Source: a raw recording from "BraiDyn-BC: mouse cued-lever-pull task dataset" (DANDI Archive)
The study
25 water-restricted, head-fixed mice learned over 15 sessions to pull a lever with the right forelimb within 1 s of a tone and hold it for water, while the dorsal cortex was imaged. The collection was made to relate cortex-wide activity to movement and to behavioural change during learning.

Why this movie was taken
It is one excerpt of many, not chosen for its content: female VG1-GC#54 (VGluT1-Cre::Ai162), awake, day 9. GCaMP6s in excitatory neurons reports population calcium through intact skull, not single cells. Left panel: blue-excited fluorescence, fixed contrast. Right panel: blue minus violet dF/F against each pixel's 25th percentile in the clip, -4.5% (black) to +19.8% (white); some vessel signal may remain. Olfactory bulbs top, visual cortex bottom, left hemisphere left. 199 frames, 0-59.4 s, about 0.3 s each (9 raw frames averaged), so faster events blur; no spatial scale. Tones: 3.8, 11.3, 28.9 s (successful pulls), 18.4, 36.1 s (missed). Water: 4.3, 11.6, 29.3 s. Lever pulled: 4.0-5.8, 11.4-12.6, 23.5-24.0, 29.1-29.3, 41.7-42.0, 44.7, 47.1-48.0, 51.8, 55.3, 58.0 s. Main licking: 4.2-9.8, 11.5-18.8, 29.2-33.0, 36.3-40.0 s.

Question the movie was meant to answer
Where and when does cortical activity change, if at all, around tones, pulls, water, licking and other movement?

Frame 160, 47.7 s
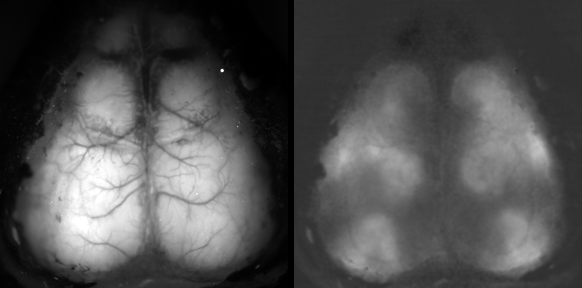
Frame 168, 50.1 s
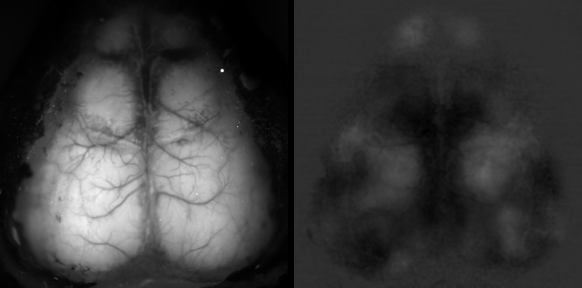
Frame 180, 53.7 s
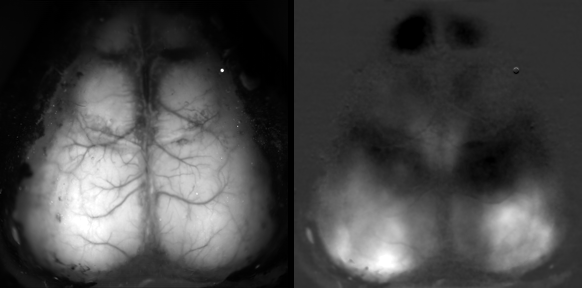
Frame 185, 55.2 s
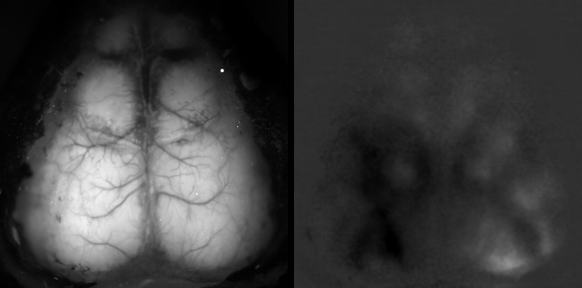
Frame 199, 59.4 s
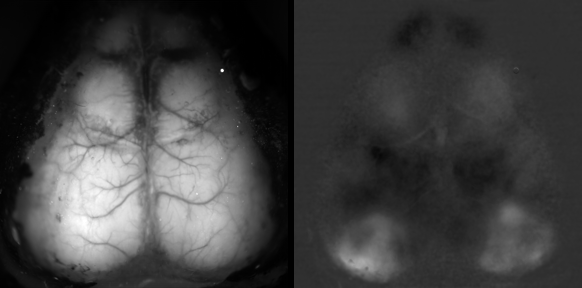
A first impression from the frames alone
Fast posterior-to-medial-frontal sequence that leaves the limb areas as low islands, with no tone, pull or main licking. Frames: both visual cortices jump from below baseline to high between 53.4 and 53.7 s. By 54.0-54.3 s they have dimmed, while retrosplenial, lateral posterior and especially medial frontal cortex are high on both sides. The two limb patches stay low inside this active surround, and by 54.9-55.2 s most of it has gone. Medial frontal cortex is this dominant at no other sampled time. Knowledge: visual, retrosplenial and medial frontal areas are anatomically connected. Inference: this could be a propagating internal event, such as an arousal or attention shift, an orienting response to an unrecorded stimulus, or a facial or eye movement without limb use. It ends about 1 s before the 55.3 s pull, so action planning is also possible. It is one event, and 0.3 s averaging cannot separate a travelling wave from areas switching in turn.

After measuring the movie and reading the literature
Untriggered back-to-front cortical burst reaches limb areas last
In one event, activity in a waiting mouse jumped in visual cortex on both sides, then in midline and medial frontal cortex, and last in the limb areas; the same set of areas lights up again in other recordings, but the full order was found in only 4 of 53 other visual bursts, which is not clearly more than chance.

The event is real; its generality as an ordered sequence is not shown, and its cause is untested because eye, face and pupil video and the raw 30 Hz channels are not available here.

Between trials, about 2 s after a brief lever touch and 1.6 s before the next, both visual cortices went from below baseline to about +13% within one 0.3 s frame at 53.7 s. Retrosplenial and lateral posterior cortex peaked a frame later, medial frontal cortex two frames later, and the limb patches three frames later. Interpolated half-rise runs from 53.55 s in V1 through 53.83 s in medial frontal to 54.0-54.2 s in limb cortex. The limb patches are late and weak rather than spared. Medial frontal cortex stands out as at no other time in the clip, though its absolute level is matched during a pull.

There are no repeated frames, shift is at most 0.05 px, and the rise is in the blue panel with little reconstructed violet change in V1. Averaging could blur the timing but not make V1 fall while medial frontal cortex rises. Right medial frontal cortex has some violet change, and the midline vessel should not be read as calcium. That midline signal otherwise peaks in this clip at logged pulls or licks, so a small unlogged movement at 54.0-54.3 s is likely. V1 rises a frame earlier.

The set of areas recurs: by eye in both other sessions of this mouse and in one other mouse, not convincingly in two more, which registered less well. By a fixed rule, 15 of 54 visual bursts have this layout, all in those two mice. The order does not hold up as a rule. Among the 15, medial frontal cortex peaked after V1 in 7, in the same frame in 7 and before in 1; the full V1, medial frontal, limb order occurs in 5 of 54, the index event included, against about 2.4 expected by shifting. A time-reversed template scored as high as a forward one, and in two mice V1 lagged medial-frontal-dominant peaks in 9 of 13.

Visual jumps in general, 37 in four clips, come in quieter moments (p 0.001), and 24 of 37 are followed by a pull within 1.8 s (p 0.0008). Because the task makes mice wait 3-4 s without pulling, that is not evidence of planning.

My reading is a recurring co-activation of visual, retrosplenial and medial frontal cortex in waiting, with one strikingly ordered example. The source passages read plot pull-aligned averages and note that visual and retrosplenial traces follow the pupil. The nearest paper opened, PMC12871110, already reports recurring retrosplenial and visual motifs and pre-movement activity. What is left is the medial-frontal phase with low limb islands, and whether eye or pupil changes come before the V1 jump.

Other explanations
1) Unlogged face, eye, whisker or postural movement drives the whole event, about 30%. For: the violet midline transient at 54.0-54.3 s and the 54-56 s load bin. Against: V1 rises a frame earlier; in rec_16130969 the layout (f178-181) comes before the midline brightens at f182. Eye movement or a blink would show in neither measure, so this rival is open.
2) Preparation of the next pull, about 10%. For: 24 of 37 V1 jumps precede a pull. Against: the task imposes 3-4 s without pulling and extends the wait after a pull, so quiet waiting and the next pull are tied together; some matches have no pull for more than 4 s.
3) Blood flow, brain motion or display, under 5% for V1 and RSC, somewhat more for right M2. Against: blue-driven, bilateral, area-specific delays, shift at most 0.05 px. It does explain the bright midline vessel.
4) Chance alignment of independent visual and frontal fluctuations producing this order: not excluded. The strict-order null gives 0.09 hits in this clip (p 0.09) and about 2.4 over all clips against 5 seen.
5) Travelling wave versus areas switching in turn: cannot be separated at 0.3 s.
6) Hippocampal-ripple-linked event: untestable here.

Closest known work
Nearest opened: PMC12871110 (in part): resting-state widefield motifs in mice, including retrosplenial, visual and parietal-retrosplenial motifs, with activity related to forepaw movement at lags of about 1 s. Same: recurring area-shaped motifs in spontaneous activity, some before movement. Left as new: the medial-frontal-dominant phase with low limb islands, as one clear event plus a recurring layout; the ordered sequence is not established.
PMC9671502 (opened in part): self-initiated lever pulls, cortex-wide change seconds before the pull, body movement decreasing beforehand. Differs: limb and motor cortex most informative, visual least.
PMC7096182 (opened in part): imaging around hippocampal ripples; medial (RSC, parietal) and visual subnetworks most activated, medial-to-lateral order. Differs: sleep or anaesthesia, and here V1 is not later than RSC.
PMC9876570 (abstract only): awake ripples, RSC voltage deactivation with glutamate activation.
PMC8385384 (opened in part): flow method; nothing matching in the passages read.
PMC3928052 (Mohajerani 2013): seen only as a reference in PMC12871110; could not be opened. Yamawaki 2016 (RSC-M2 projection): reference only.

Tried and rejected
Order as a general rule: rejected for now. A time-reversed four-frame template scored up to 0.71-0.83 in the clips with repeats, as high as forward hits (0.77-0.82). Selecting on M2-dominant peaks, V1 led in 12, tied in 8, lagged in 3 of 23 in mice 54 and 53 (11 vs 3 without the index, sign test about 0.06), but led in 3, tied in 1 and lagged in 9 of 13 in the other two mice. V1-to-M2 cross-correlation peaks at zero lag in five clips and at +1 frame, barely, in the main clip (0.32 vs 0.29). The strict-order rule is not above chance in 5 of 6 clips; its thresholds were chosen after seeing the event.
Midline violet proxy: catches only 3-5 of 10-16 pulls in mouse 54 clips, so its absence means little; it had no peak within 0.9 s of most other V1 jumps. Violet is rebuilt from 8-bit panels, not the raw channel. Duplicated frames and rigid motion: none.

